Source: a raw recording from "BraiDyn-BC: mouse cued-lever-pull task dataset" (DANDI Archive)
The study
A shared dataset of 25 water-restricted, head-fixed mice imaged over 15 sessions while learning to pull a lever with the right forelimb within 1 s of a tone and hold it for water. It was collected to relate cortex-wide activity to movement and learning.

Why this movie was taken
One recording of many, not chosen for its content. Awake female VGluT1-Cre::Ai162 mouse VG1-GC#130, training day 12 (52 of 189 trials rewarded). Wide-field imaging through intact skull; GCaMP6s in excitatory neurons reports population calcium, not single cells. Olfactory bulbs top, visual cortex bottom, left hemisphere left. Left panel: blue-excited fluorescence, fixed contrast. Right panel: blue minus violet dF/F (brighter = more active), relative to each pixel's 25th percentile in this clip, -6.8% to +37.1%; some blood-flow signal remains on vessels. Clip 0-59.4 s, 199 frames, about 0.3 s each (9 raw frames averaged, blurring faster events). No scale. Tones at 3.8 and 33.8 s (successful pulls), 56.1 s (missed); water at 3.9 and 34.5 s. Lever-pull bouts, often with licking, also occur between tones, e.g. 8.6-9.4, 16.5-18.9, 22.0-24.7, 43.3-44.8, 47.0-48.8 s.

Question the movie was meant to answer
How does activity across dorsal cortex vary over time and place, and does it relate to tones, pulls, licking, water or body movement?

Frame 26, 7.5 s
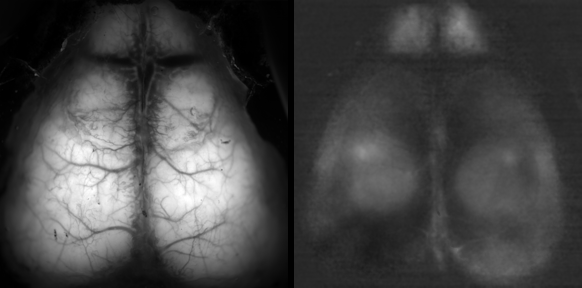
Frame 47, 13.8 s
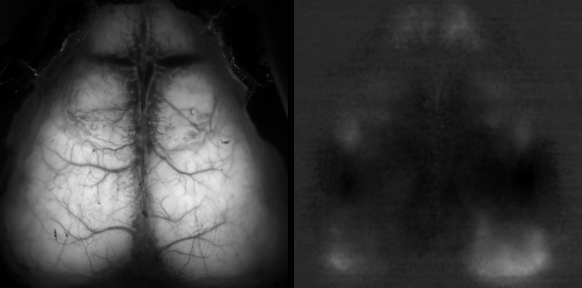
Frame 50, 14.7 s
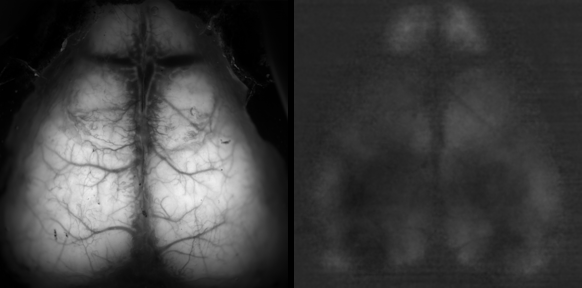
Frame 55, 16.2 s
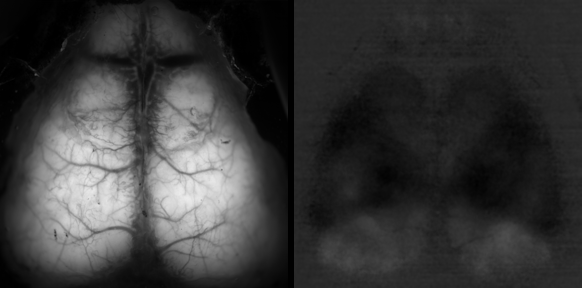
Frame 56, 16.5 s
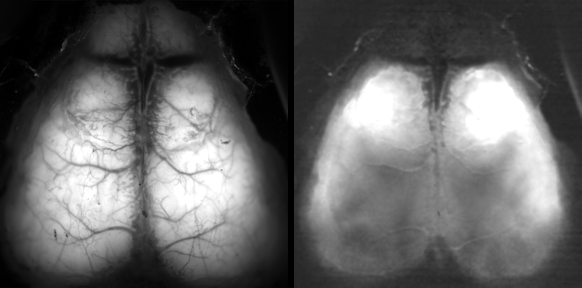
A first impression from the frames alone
The bulbs are at or below reference just before several frontal surges and pull bouts, so their trough may mark an upcoming movement. The notes stress that the bulbs rise late, with the limb state. The frames also show the opposite phase: the bulbs are dark at about 3.3-3.6 s, 21.3-21.6 s, 28.8-29.1 s, 33.9 s, 46.5-46.8 s and 57.6-59.1 s. Each of these comes before or overlaps the start of a frontal rise or listed pull bout. Cortex is in different states at these times, so this is not simply one global dip. A breathing pause, slower sniffing or top-down inhibition of the bulb before action are all possible (inference). The 14.1, 16.5 and 39.6 s bursts began with the bulbs dim or near reference rather than clearly dark, so the relation is not absolute. A slow recovery cycle after each bulb peak could also produce it by chance.

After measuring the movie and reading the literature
Olfactory bulbs dim between bouts, brighten late
In five mice pulling a lever for water, the olfactory bulbs were dimmer than usual before 53 of 76 bouts of pulling or licking, but so was touch cortex (61 of 76), so the dimness mostly marks the quiet gap between bouts and is not shown to be a bulb signal announcing movement.

Three tests could not be run: breathing, the violet channel alone, and whole sessions. The test for a bulb-specific signal was run and came out against it: touch cortex is low before bouts as often as the bulbs.

The observation itself holds. The two bulbs rise and fall together (r = 0.98), and sit dark beside already bright frontal cortex at 21.6, 33.9 and 59.1 s. Across six movies of five mice they were below their median before 53 of 76 bouts of pulling or licking, and at 49 of 62 frontal surges. The dip is significant in five of six movies at the main setting. It is present in raw blue fluorescence and survives subtraction of surrounding tissue. Averaging to 0.3 s blurs the exact order at onset but cannot make a dip lasting a second or more. 'Dark' is relative to this clip.

The meaning is mostly ordinary. Touch cortex was below median before 61 of the 76 bouts. Both belong to a cycle in which activity rises with a bout and fades during quiet. The bulbs run 0.3-1.2 s behind touch cortex in all six movies, so they are still dark as frontal cortex flares. Past activity of three cortical regions accounts for the bulb's pre-onset dip in six of six movies; touch cortex alone fails in one, and the lever and lick record in two.

Does the trough announce movement? Bulb level predicts an onset until elapsed time is included (p = .003, then .12; .055 in a variant). Comparing gaps at the same elapsed time, a small extra dip remains in 33 of 59 (p = .042), but touch cortex has as much (36 of 59, p = .015). Before tones, which come only after 3-4 s without a pull, the bulbs were low for 13 of 15 answered and 5 of 5 quiet missed tones. Five misses make that weak, and one was followed by licking.

One fact resists. In mouse #130, 28 of 31 bulb troughs fall near an onset, more tightly than touch cortex (23 of 36); the other mice are at chance, 18 of 35. Yet that mouse shows no extra dip once elapsed time is matched (13 of 28 gaps).

The source paper says the bulb follows the pupil, which in its example session moves after the pull. A related lever study reports lowered motor cortex and less movement before pulls. Sniffing is known to drive the bulb without odour, so it is a plausible driver, but this is inference.

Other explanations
(1) Pre-movement breathing pause or slow-sniff phase. For: bilateral darkening beside bright frontal cortex (frames 73, 114); OB minimum at +0.6 s around bouts in other4; tight coupling in #130, 28/31 troughs. Against: no extra dip in #130 once elapsed time is matched (13/28 gaps, p=.29); quiet misses as low as hits. No airflow record. About 8%.
(2) Top-down or neuromodulatory suppression of the bulb before action. Same evidence as (1), which it cannot be told from; the matched residual is no larger than in S1. About 5%.
(3) Blood flow or display artefact. Against: raw blue r=.99 with corrected, surround sd .05-.33%, OB swing about 19%. Violet alone untested. About 4%.
(4) Chance from an OB rhythm independent of behaviour. Circular shifts reject this for onset level in 5 of 6 movies at gap 1 s, but trough coupling is at chance in 3 of 5 mice. About 3%.

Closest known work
Nearest: PMC12307678 (opened, passages): same dataset; OB follows the pupil time course, and the pupil moves after the pull. Same late bulb phase. Left as new: the pre-onset trough count (53/76), the OB lag behind S1, and the test showing it is not bulb-specific.
PMC9671502 (opened, passages): wide-field calcium before self-initiated lever pulls; motor cortex inhibition from ~5 s before, fewer movements beforehand, 3 s lockout. Same low, quiet approach to a pull; no OB in the passages returned.
PMC9298976 (opened, passages): rat OB and M1 field recordings; sniffing rises before stimulated locomotion. Opposite direction, different signal.
PMC3610170 (opened, passages): OB population calcium follows breathing/sniffing without odour. Mechanism only.
PMC7378796 (opened, passages): OB neurons lock to sniffs; no action onset.
PMC4053074 (opened, passages): OB field potential follows respiration; no lever task.
PMC11209646, PMC5883328 (abstracts only): arousal affects cortical areas differently.

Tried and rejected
Bulb-specific dip: rejected, S1 low before 61/76 bouts against OB 53/76, with an equal matched residual. Violet-subtraction or surround-light artefact: not supported. OB predicting the next bout beyond elapsed time: frame-level p .055-.12, gap-level p=.042 but not bulb-specific. Hit against quiet-miss tones: no difference, p=.76, low power. Residual after cortical history: 0 of 6 significant; after S1 alone 1 of 6; after lever+lick 2 of 6. Trough coupling in all mice: rejected, one mouse of five. No multiple-test correction was applied. Cannot be run here: violet alone, airflow, full sessions. Nine literature searches found no report of this exact dip.

